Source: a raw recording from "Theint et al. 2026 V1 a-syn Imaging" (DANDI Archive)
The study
Lewy body dementias involve alpha-synuclein aggregates in cortical neurons and impaired visual perception. The authors inject primary visual cortex (V1) of Thy1-jRGECO1a mice with alpha-synuclein pre-formed fibrils, which seed aggregates, or a control solution, and image the awake mice through a cranial window over the following months.

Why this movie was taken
It is one of many recordings made to compare spontaneous and visually evoked activity. This one is spontaneous, in front of a black screen, 4 months after injection; the file does not say which injection the mouse got. Head-fixed mouse, upper layers of V1. jRGECO1a is a red calcium indicator that brightens in neurons and their processes when they fire; it does not report aggregates. Left: fluorescence at fixed contrast. Right: same field, dF/F against each pixel's 30th percentile in the clip, 0% black to +60% white; faint flickering grain is photon noise. Single plane, 10 Hz raw, 4 frames averaged (0.4 s per movie frame); 0 to 59.6 s, an excerpt (600 of 3000 raw frames). Pixels 1.1 µm. Frames are rigidly aligned and smoothed; motion in depth remains and bleaching is uncorrected. No stimulus times. The view may be rotated or mirrored.

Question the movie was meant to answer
Which cells are active without visual stimulation, how often, and how strongly?

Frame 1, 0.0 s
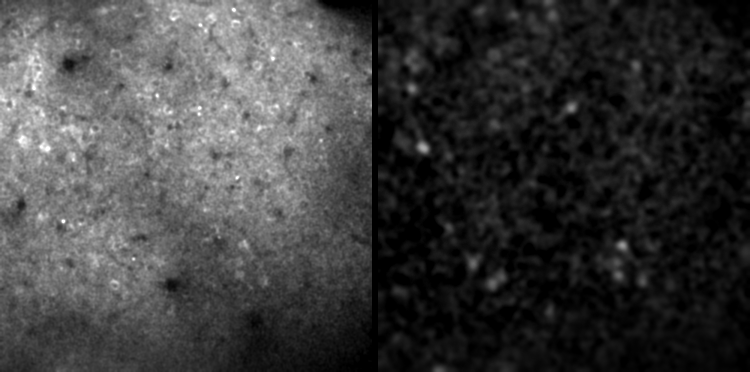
The tissue is a living sheet of upper-layer visual cortex, in which neurons, mostly excitatory in this Thy1 line, sit in a dense felt of dendrites and axons. Spikes open voltage-gated calcium channels, and calcium binding brightens jRGECO1a. In V1 of anaesthetised Thy1-jRGECO1a mice the signal halves about 0.11 to 0.18 s after its peak (PMC6181368), so each 0.4 s frame reports recent firing rather than single spikes, and a cell that stops firing can fade within one frame. Many somata appear as rings because the indicator fills the cytoplasm and is largely kept out of the nucleus. The haze between them is neuropil, and the dark round gaps and bands are probably blood vessels, which carry no indicator and shadow what lies below. Compact, constantly bright spots could be indicator-filled cells or autofluorescent deposits; brightness alone does not show firing.

With only a black screen in view, activity should come mainly from recurrent cortical input, thalamic drive and arousal state. In other work, alpha-synuclein aggregates alter neuronal excitability, but this mouse's injection is unknown.

The network begins in a sparse, quiet state. About ten soma-sized spots stand modestly above their own baselines, scattered or in a loose cluster, and one appears to have a short process attached. The neuropil is only about 5% above its quiet level, so no widespread synchronous event is under way.

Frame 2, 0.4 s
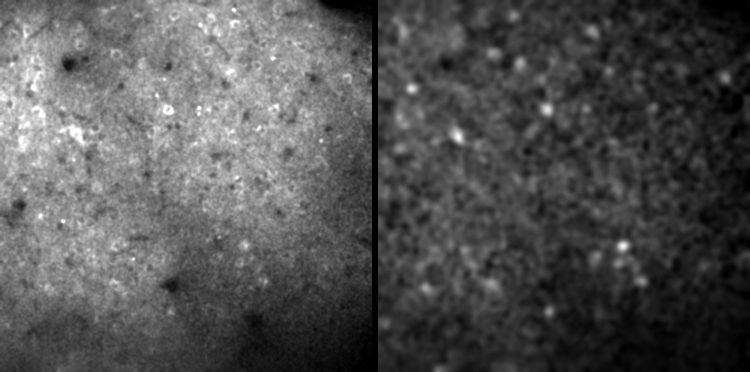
The network leaves its quiet state in a brief surge of shared activity. The neuropil, made of many axons and dendrites, rises from about 5% to 14% above its quiet level across the whole field, most strongly on the left, while about twice as many somata stand out as at the start. In mouse V1 neuropil signals are known to be coherent over at least 200 µm (PMC5519560), so a common synaptic drive, perhaps with arousal, fits a rise this broad and fast. Resting rings, vessel gaps and compact spots keep their form and place, so a change of focal plane is unlikely to be its main cause.

Two somata newly stand out in the upper part of the field, one a distinct ring that was barely visible before. The lead soma of the lower cluster and one near the field's edge brighten in place, as expected when spikes add calcium. Two spots that were bright at the start fade within one frame; with an indicator that sheds calcium this fast, they may simply have stopped firing.

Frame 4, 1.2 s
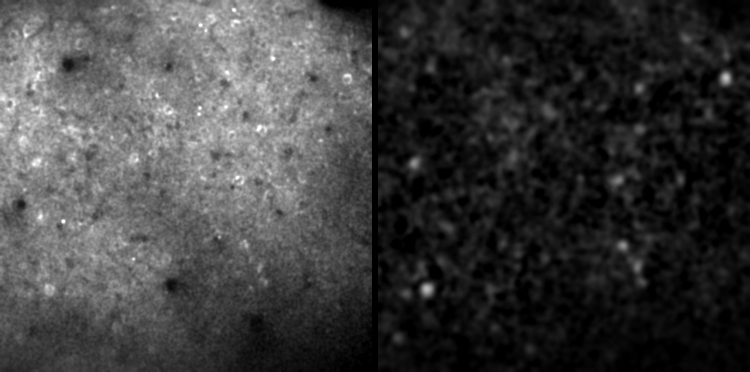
The shared surge ends within 0.8 s and leaves a few neurons firing separately. The neuropil falls from 14% to about 5% above its quiet level, so the common drive was brief, while the resting structure of the tissue stays the same.

The soma near the field's edge gives the clearest transient: it peaks about 70% above its surroundings at 0.8 s and is down to about 40% at 1.2 s. The lead soma of the lower cluster follows a similar course, near 65% and then 35%. Both fit short bursts that peak just after the neuropil and then end, after which calcium is pumped out of the cytoplasm.

The ringed soma in the upper field is strongest at 0.8 s, beside a short curved process that may be its dendrite, and drops to about a third in the next frame, which is within reach of this fast indicator once spiking stops. A cell low on the left brightens at 1.2 s while neuropil is falling, so it is probably firing on its own rather than carried by the surge.

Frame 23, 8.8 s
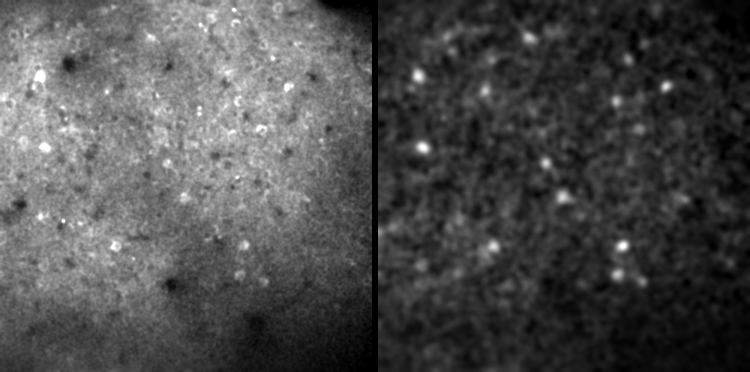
The network falls nearly silent, then becomes much more active, with different neurons taking turns. By 2.4 s neuropil drops about 12% below its quiet level and hardly any soma stands out. Fixed compact spots keep their brightness, and rings and vessel gaps stay in place, so a shared loss of synaptic drive explains this better than dimmer illumination or a change of focus.

Activity partly returns by 4.8 s: the edge soma responds again, while another at the tissue margin glows strongly and fades within a second. The lead soma of the lower cluster flares at 5.6 s, flares harder at 7.6 s while neuropil is still low, dims by 8.4 s and rises again at 8.8 s, so it fires in separate bursts. At 8.8 s two neighbours join it, neuropil is about 11% up, and a dozen or more somata across the field are active above it, probably because recurrent input, perhaps with arousal, pushed many toward threshold together. Most differ from those active at 1.2 s, so participation changes from one episode to the next.

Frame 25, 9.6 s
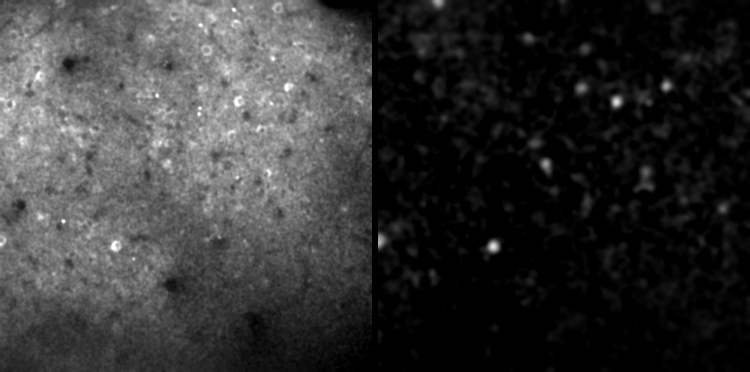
The episode collapses within 0.8 s, leaving a few neurons that keep firing. By 9.6 s the neuropil has fallen from 11% above to its quiet level, consistent with loss of shared synaptic drive once recurrent excitation fails.

The strongest evidence for firing is a soma in the upper field that is still rising at 8.8 s, reaches about 55% above its surroundings at 9.2 s and holds near 50%. A nearby soma peaks at 9.2 s and then dims more slowly than the indicator's own decay, so some spiking probably continues. Another soma in mid-field does likewise, beside a short extension that may be its proximal dendrite. A ringed soma in the lower left holds and then brightens, so it may have fired again.

The lead soma of the lower cluster falls from about 70% to 17% in one frame, and a bright soma near the left margin also fades; silence and rapid calcium clearance can account for that. The resting structure matches its usual form slightly less well at 9.2 s, so a small tissue shift may have added to the turnover.

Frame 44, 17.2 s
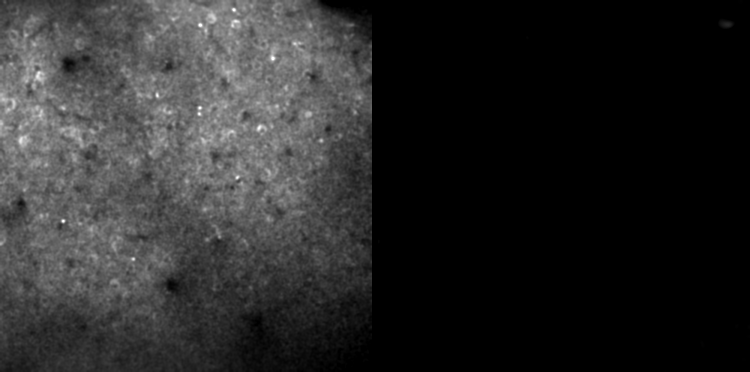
Neurons keep taking turns until about 16 s, and then almost the whole network falls quiet together. The ringed soma in the lower left stays strong until 12.0 s, is nearly back to rest by 13.2 s and rises weakly again between 13.6 and 15.2 s. One spike's signal is far shorter, so it probably fired a long train and then more bursts. The bright upper soma of 9.6 s fades in place over roughly 3 s, again too slowly for clearance alone.

At 11.6 to 12.0 s a soma near the right margin becomes the strongest, about 75% above its surroundings, and one far lower left joins it; the mid-field soma of 9.2 s has meanwhile risen a second time. At 16.0 s neuropil rises broadly with few active somata, so shared input may have stayed mostly subthreshold.

By 17.2 s neuropil lies about 14% below its quiet level and almost no soma is active. Compact spots keep their full brightness and rings keep their form, which argues against dimmed excitation, blood absorption or displacement. A collective lapse in synaptic drive is likelier, as at 2.4 s.

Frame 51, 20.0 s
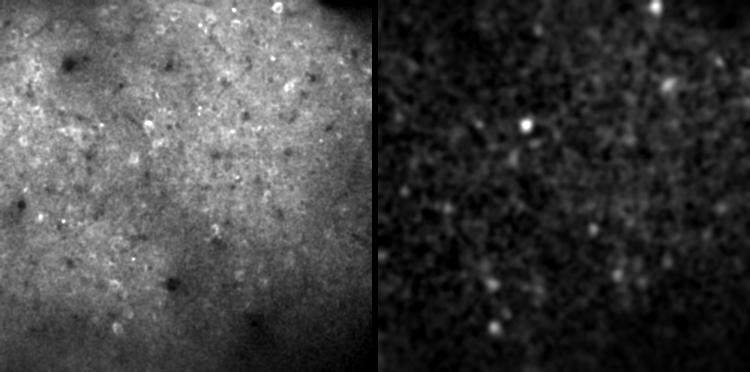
The network resumes sparse, asynchronous firing almost at once. Neuropil recovers from 14% below its quiet level to that level within 0.4 s and is about 6% above it by 18.0 s, so the lapse ends as abruptly as it began. The tissue's resting structure is the same before, during and after, which fits synaptic drive returning better than brain tissue moving back into place.

At 18.0 s two neighbouring somata in the lower left light up together, perhaps through shared input, and both are back near rest by 18.4 s, as short bursts would be. From 19.2 s others take over. The clearest is a mid-field soma that appears at 19.6 s and brightens in place to about 60% above its surroundings at 20.0 s, as expected if successive spikes add calcium faster than it is cleared. A soma in the upper right holds its signal over the same frames, and one in the far lower left strengthens from 19.2 s. A strong left-side soma active from 18.8 to 19.6 s is silent in the next frame, which this fast indicator allows.

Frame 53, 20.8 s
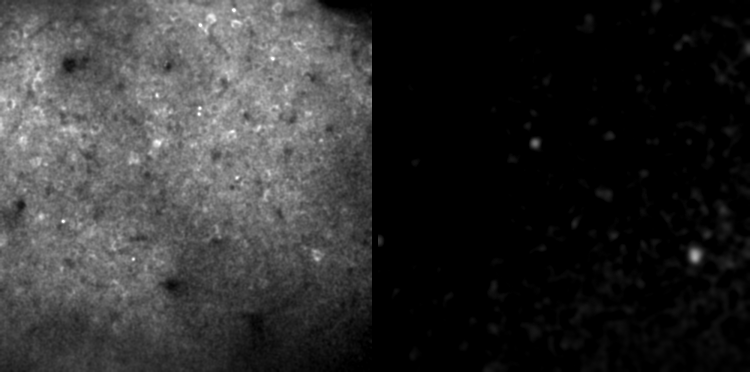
A single neuron fires strongly at 20.4 s, and then shared activity lapses again. The responding soma lies right beside the mid-field soma of 20.0 s. It was only faint then, and it brightens sharply in place in the raw image too, with what may be a short dendrite attached. A burst of spikes fits best, since neuropil stays modest and few other cells join. Its neighbour dims in place meanwhile, so the two did not peak together; this does not show that one drove the other.

At 20.8 s neuropil drops from about 4% above to 4% below its quiet level, least toward the lower right, and most somata stop standing out. The resting structure is unchanged over the whole field, so an uneven withdrawal of input fits better than a tilt of the tissue. The burst soma keeps more than half its signal above its surroundings, consistent with calcium being cleared or a few more spikes. A soma in the lower right, already rising at 20.4 s, reaches its peak now, so it fires through the lapse.

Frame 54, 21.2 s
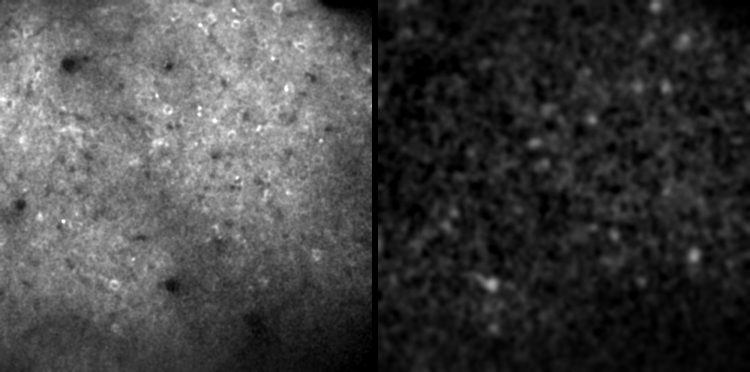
Shared input returns across the field, but it recruits few neurons. Neuropil climbs from 4% below to 7% above its quiet level within one frame, almost everywhere. The resting structure of the tissue matches equally well in both frames, so the rise reports calcium in many axons and dendrites rather than tissue moving back into view. Few somata stand out above it, so for most cells the input probably stayed below spike threshold.

Against that rise, the burst soma of 20.4 s dims further, to a bit over 20% above its surroundings. Its slow tail suggests that a few more spikes followed the burst. The lower-right soma also dims in place, as expected after a brief response. The strongest newcomer is a ringed soma in the lower left with a short process, probably a dendrite. It goes from near rest to about 30% above its surroundings in this one frame while the tissue around it keeps its form, so it has probably begun to fire.

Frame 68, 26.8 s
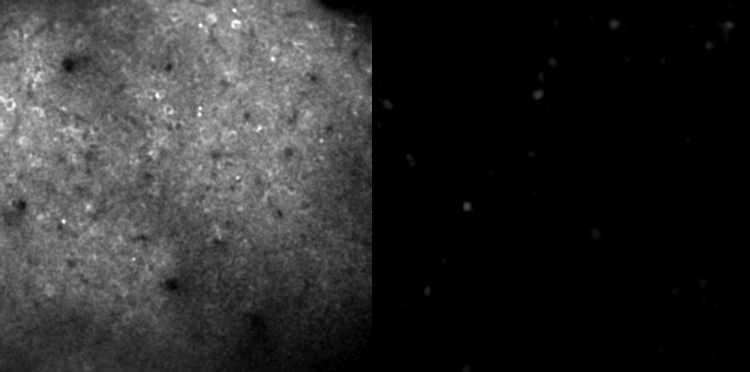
Activity passes between small groups of neighbouring neurons until shared drive lapses suddenly. The ringed lower-left soma stays bright to 22.0 s as neighbours join it, so it was firing rather than coming into view. At 22.4 s it is silent while one close neighbour flares, and by 23.2 s another just below is prominent.

Several left-side somata then light up close together at 24.0 s, followed at 24.8 s by a brighter pair nearer the left margin. Shared local input could explain such clustering.

Neuropil fluctuates, mostly between its quiet level and 8% above it, rather than running down. It then plunges from about 5% above to 8% below in the single frame before 26.8 s, while compact spots and resting structure persist. A collective drop in synaptic drive fits this best. The clearest soma still above baseline, apparently from the 24.0 s cluster, had flared again at 26.4 s, so what remains is probably the tail of that burst.

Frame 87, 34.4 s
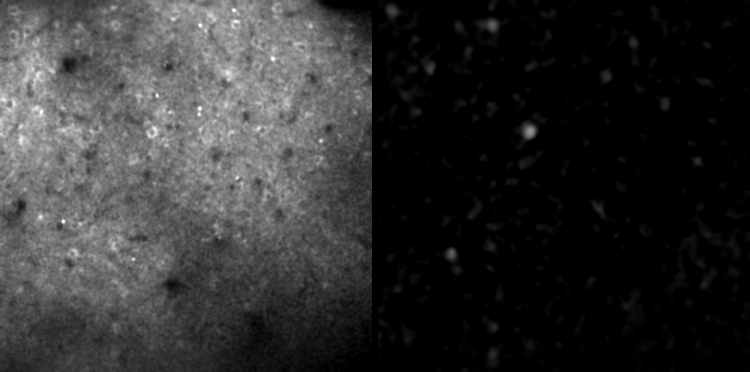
Neurons keep firing sparsely and in turn, while neuropil recovers from its 26.8 s low but never builds into a strong shared event. A soma in the far lower left is faint at 26.8 s, brightens to 28.0 s, dips, and rises again at 28.8 s before fading. Two separate rises at one site make repeated bursts likely.

A strong soma in the upper left at 28.0 s is nearly back to rest in the next frame, as a brief burst would be. Others follow: one low in the field at 30.4 s, apparently the neighbour that flared at 22.4 s, then a pair near the upper right margin at 32.0 s. A member of the lower cluster responds at 31.2 s and gives the strongest transient of this stretch at 32.8 s, about 75% above its surroundings.

Neuropil rises by only 3 to 5% at 29.2 and 32.8 s and recruits few somata, so any shared input probably stayed mostly subthreshold. By 34.4 s it is slightly below its quiet level, and a ringed soma left of mid-field is the strongest signal. The resting structure is unchanged, so it has probably fired.

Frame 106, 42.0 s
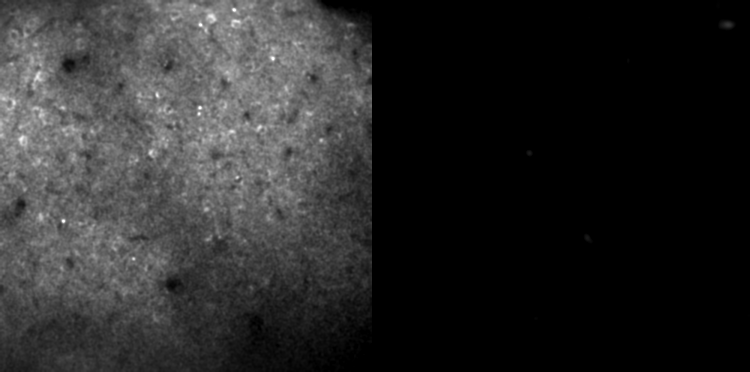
A set of neurons fires together again, others follow, and then the network falls quiet as one. The ringed soma of 34.4 s dims within a frame. Neuropil rises to about 5%, and at 36.4 to 36.8 s a group of widely spaced somata glows strongly. About half of the neurons that stood out at 9.2 to 11.6 s are in it, far more than chance would give, so shared recurrent or arousal-related input probably re-engaged a common group. The resting structure changes slightly until about 39 s, so a small focus shift may have helped.

A lower mid-field soma keeps firing from 36.4 to 39.2 s, reaching about 80% above its surroundings at 38.0 s, and a group near the left margin flares with it. Neuropil then stays just below its quiet level while a low soma peaks at 40.0 s and rises again at 41.6 s, so single cells need no raised neuropil.

By 42.0 s neuropil lies about 13% below its quiet level and almost no soma is active, while compact spots keep their brightness. Lost synaptic drive explains this better than dimmed light or displacement.

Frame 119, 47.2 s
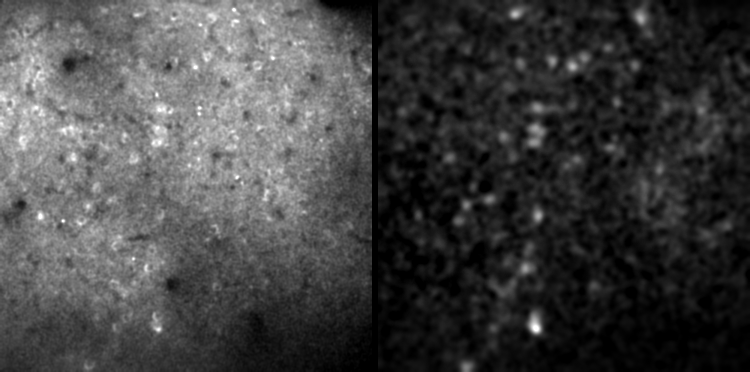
Neurons start firing again before the neuropil has recovered, then shared drive builds. At 42.4 s neuropil is still about 6% below its quiet level, yet an upper-field soma and one left of mid-field are already rising. The first peaks at 43.2 s and dims in place to a ring, as expected while calcium is cleared. The second stays bright for about 2.4 s, so it probably kept firing. Neuropil stays near its quiet level to 43.6 s, so these cells seem to fire without broad synchrony.

Other cells take over: one near the upper tissue margin at 44.8 s is back to its resting ring by 45.6 s, when neuropil dips again, mostly on the left.

From 46.4 s neuropil rises, and at 47.2 s it is about 7% up and some two dozen somata are active. A low soma flares from near rest to about 90% above its surroundings, one of the strongest responses so far. A neighbour of the earlier mid-field cell, bright since 46.4 s, is among the others. The resting structure is unchanged, so shared recurrent or arousal-related input, not refocusing, probably recruits them together.

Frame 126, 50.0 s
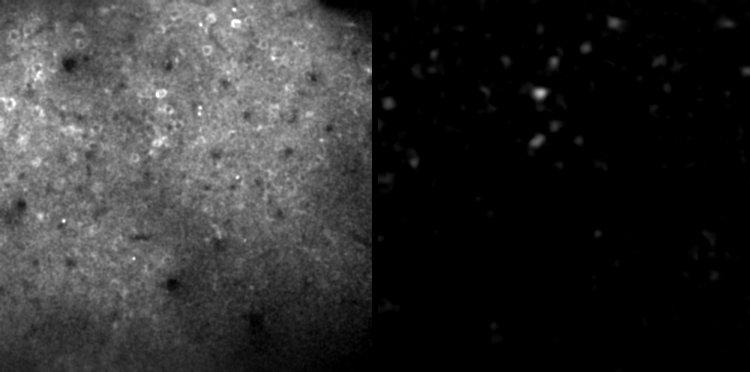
A brief rise in shared activity gives way to neurons firing in turn, and then the shared drive falls away. Neuropil peaks about 8% up at 47.6 s, with as many somata active as in the frame before, although the strongest low soma of 47.2 s is already dimming in place. By 48.4 s neuropil and most somata have returned to rest, so the shared input was short.

The clearest single-cell response follows at 48.8 s: an upper-right soma flares with little neuropil signal around it, then fades in place over about a second, slowly enough that some spiking probably continued. An upper soma peaks at 49.2 s and dims, while a cell at the right margin stays bright to 49.6 s, so it probably kept firing.

At 50.0 s neuropil drops from 5% above to 5% below its quiet level within one frame. Several upper-half somata stay visible, including a mid-field cell fading in place since 49.6 s and a brighter newcomer above it. Compact spots and resting structure are unchanged, so the newcomer has probably fired while the network around it lost input.

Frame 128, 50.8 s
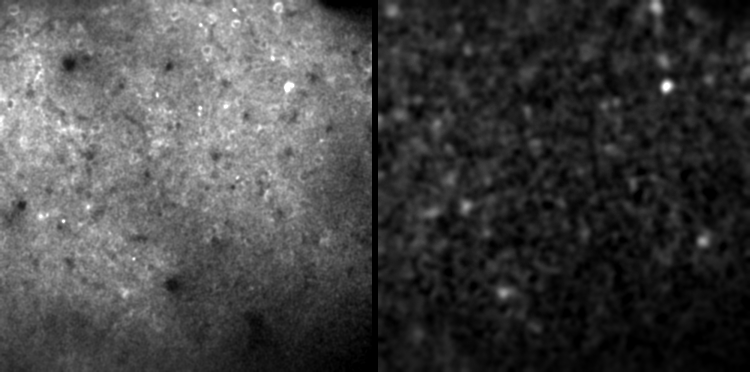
Shared input returns, and one neuron that burst two seconds earlier bursts again. The somata bright at 50.0 s, including the newcomer, are almost back to rest 0.4 s later. Their drop is no faster than this indicator can lose calcium, and the resting structure is unchanged, so brief firing that ended is a fair reading.

Neuropil is still just below its quiet level at 50.4 s and about 8% above it at 50.8 s, across the field. Many axons and dendrites gain calcium at once, which points to common synaptic drive, yet only about a dozen somata stand out, so it recruited few cells.

An upper-right soma, in the same place as the one that flared at 48.8 s, goes from near rest to a compact, filled spot, the brightest cell in the raw image as well. Its neighbours change little, so a second burst fits best. A soma on the lower right, faint at 50.4 s, also brightens in place, so it is probably firing. Two weaker newcomers on the lower left appear with the neuropil rise and may have been recruited by it.

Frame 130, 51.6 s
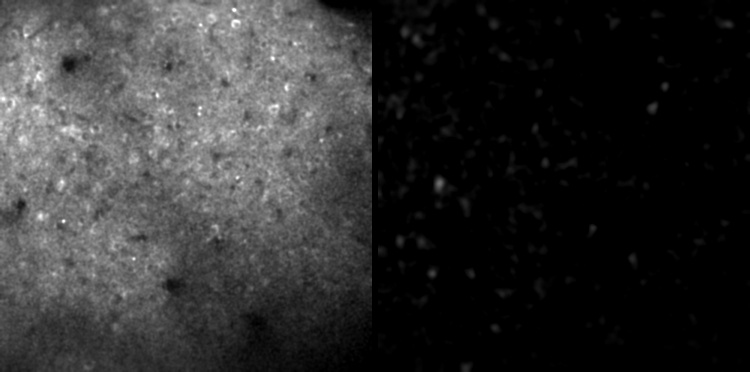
The shared rise lasts less than a second and then collapses. At 51.2 s neuropil is still about 8% above its quiet level and some fifteen somata stand out. The upper-right soma dims in place from its filled spot, as expected as spiking wanes and calcium is cleared, and the lower-right soma fades too. One of the two lower-left newcomers brightens in place, so its firing now looks more likely, while the other sinks back toward rest.

By 51.6 s neuropil lies about 4% below its quiet level, a fall of some twelve points in one frame, with most of the faint remnants on the left. The bright lower-left soma drops to about a quarter of its signal, which rapid calcium clearance allows once firing stops. Resting rings and dark gaps look crisper because the haze around them is weaker, but their form, place and the brightness of compact spots do not change. Withdrawal of synaptic drive therefore fits better than displacement. A different left-side soma just above the lost one rises while the rest falls, probably by firing on its own.

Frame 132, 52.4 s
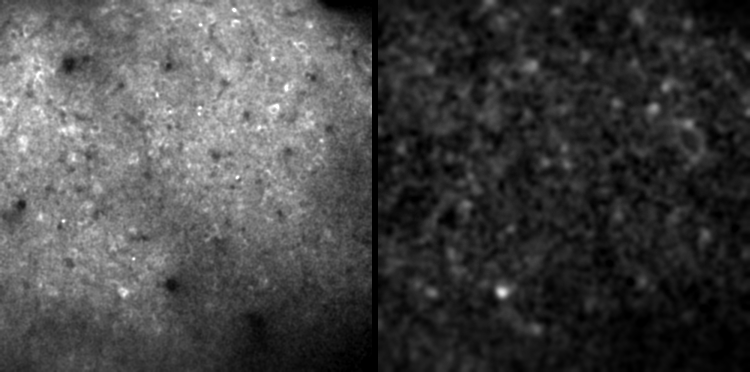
The lull lasts less than a second, and shared input then returns as one neuron starts to fire. Neuropil stays about 4% below its quiet level through 52.0 s, while the faint remnants shift from the left half to the right. The resting structure matches equally well throughout, so this is probably a change in which cells and patches are active rather than the tissue rocking. By 52.4 s neuropil is about 8% above its quiet level nearly everywhere, which fits a broad synaptic volley that few somata follow.

The clearest response is a soma in the lower left, in the same place as the weaker newcomer of 50.8 s. It is already about 25% above its surroundings at 52.0 s while neuropil is still low, then brightens in place to about 40% at 52.4 s and stands out in the raw image too. Because it leads the neuropil, a burst of spikes fits well.

An upper-right soma stays weakly above baseline throughout, so it may be firing at a low rate. The left-side soma of 51.6 s is back at rest by 52.0 s, as a brief burst would be.

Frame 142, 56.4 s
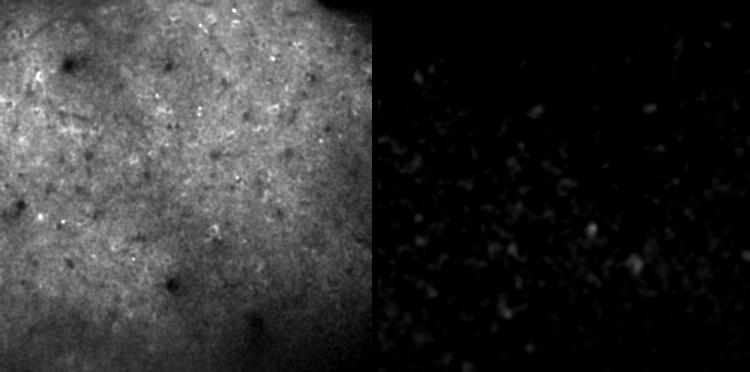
One lower-left neuron fires repeatedly, activity passes to other cells, and then shared drive drops. The soma of 52.4 s holds near 30% above its surroundings to 53.6 s, flares to about 75% at 54.0 s and stays high at 54.4 s. Its persistence and second rise point to sustained firing and then a stronger burst. Close neighbours light up at 53.2 s, perhaps through shared local input, while neuropil is only about 3% up.

The soma fades over the next 0.8 s, at a rate calcium clearance can explain. At 55.2 s neuropil is about 9% up and several widely spaced somata on the right and near the upper margin glow, perhaps recruited by common input; most are much dimmer 0.4 s later. At 56.0 s a lower mid-field soma, right of centre, flares to nearly 60%.

At 56.4 s neuropil falls from 7% above to 3% below its quiet level, most completely in the uppermost part, while resting rings and tissue form persist, so reduced synaptic drive is likelier than an optical loss. The 56.0 s soma is still visible, now at about half its peak, beside another weak spot.

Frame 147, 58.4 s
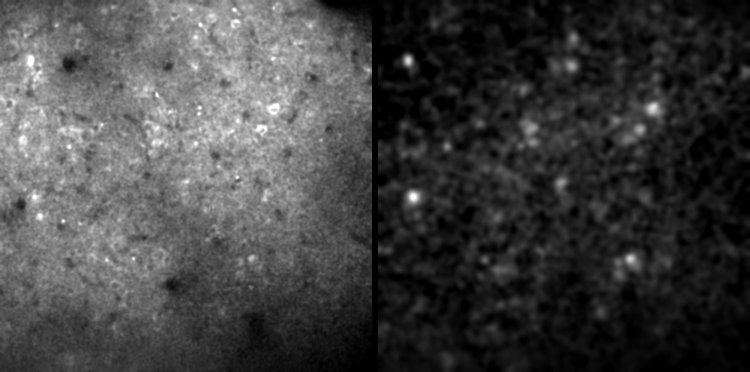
Two neurons fire on either side of a deep lapse in shared activity. As neuropil returns at 56.8 s, a mid-field soma lights up and then brightens in place at 57.2 s, which suggests several spikes. At 57.6 s it is much dimmer while an immediate neighbour lights up, so the two peaked at different times.

A ringed upper-right soma stays weakly above baseline in the same place from 56.8 to 57.6 s and is brightest at 58.4 s, which suggests repeated firing.

Neuropil drops to its quiet level at 57.6 s and to about 8% below it at 58.0 s, when almost no soma stands out. Compact spots and resting rings persist, so this is probably a collective lapse in input, like that at 42.0 s. Both cells respond again at 58.4 s.

With that return, several scattered somata glow. Two near the left margin are bright in the raw image too, and one in the lower right is strongest, nearly 60% above its surroundings and close to a weak spot of 56.4 s. Shared input probably recruited them above raised neuropil; the resting structure changes slightly here, so a small tissue shift may add to the count.

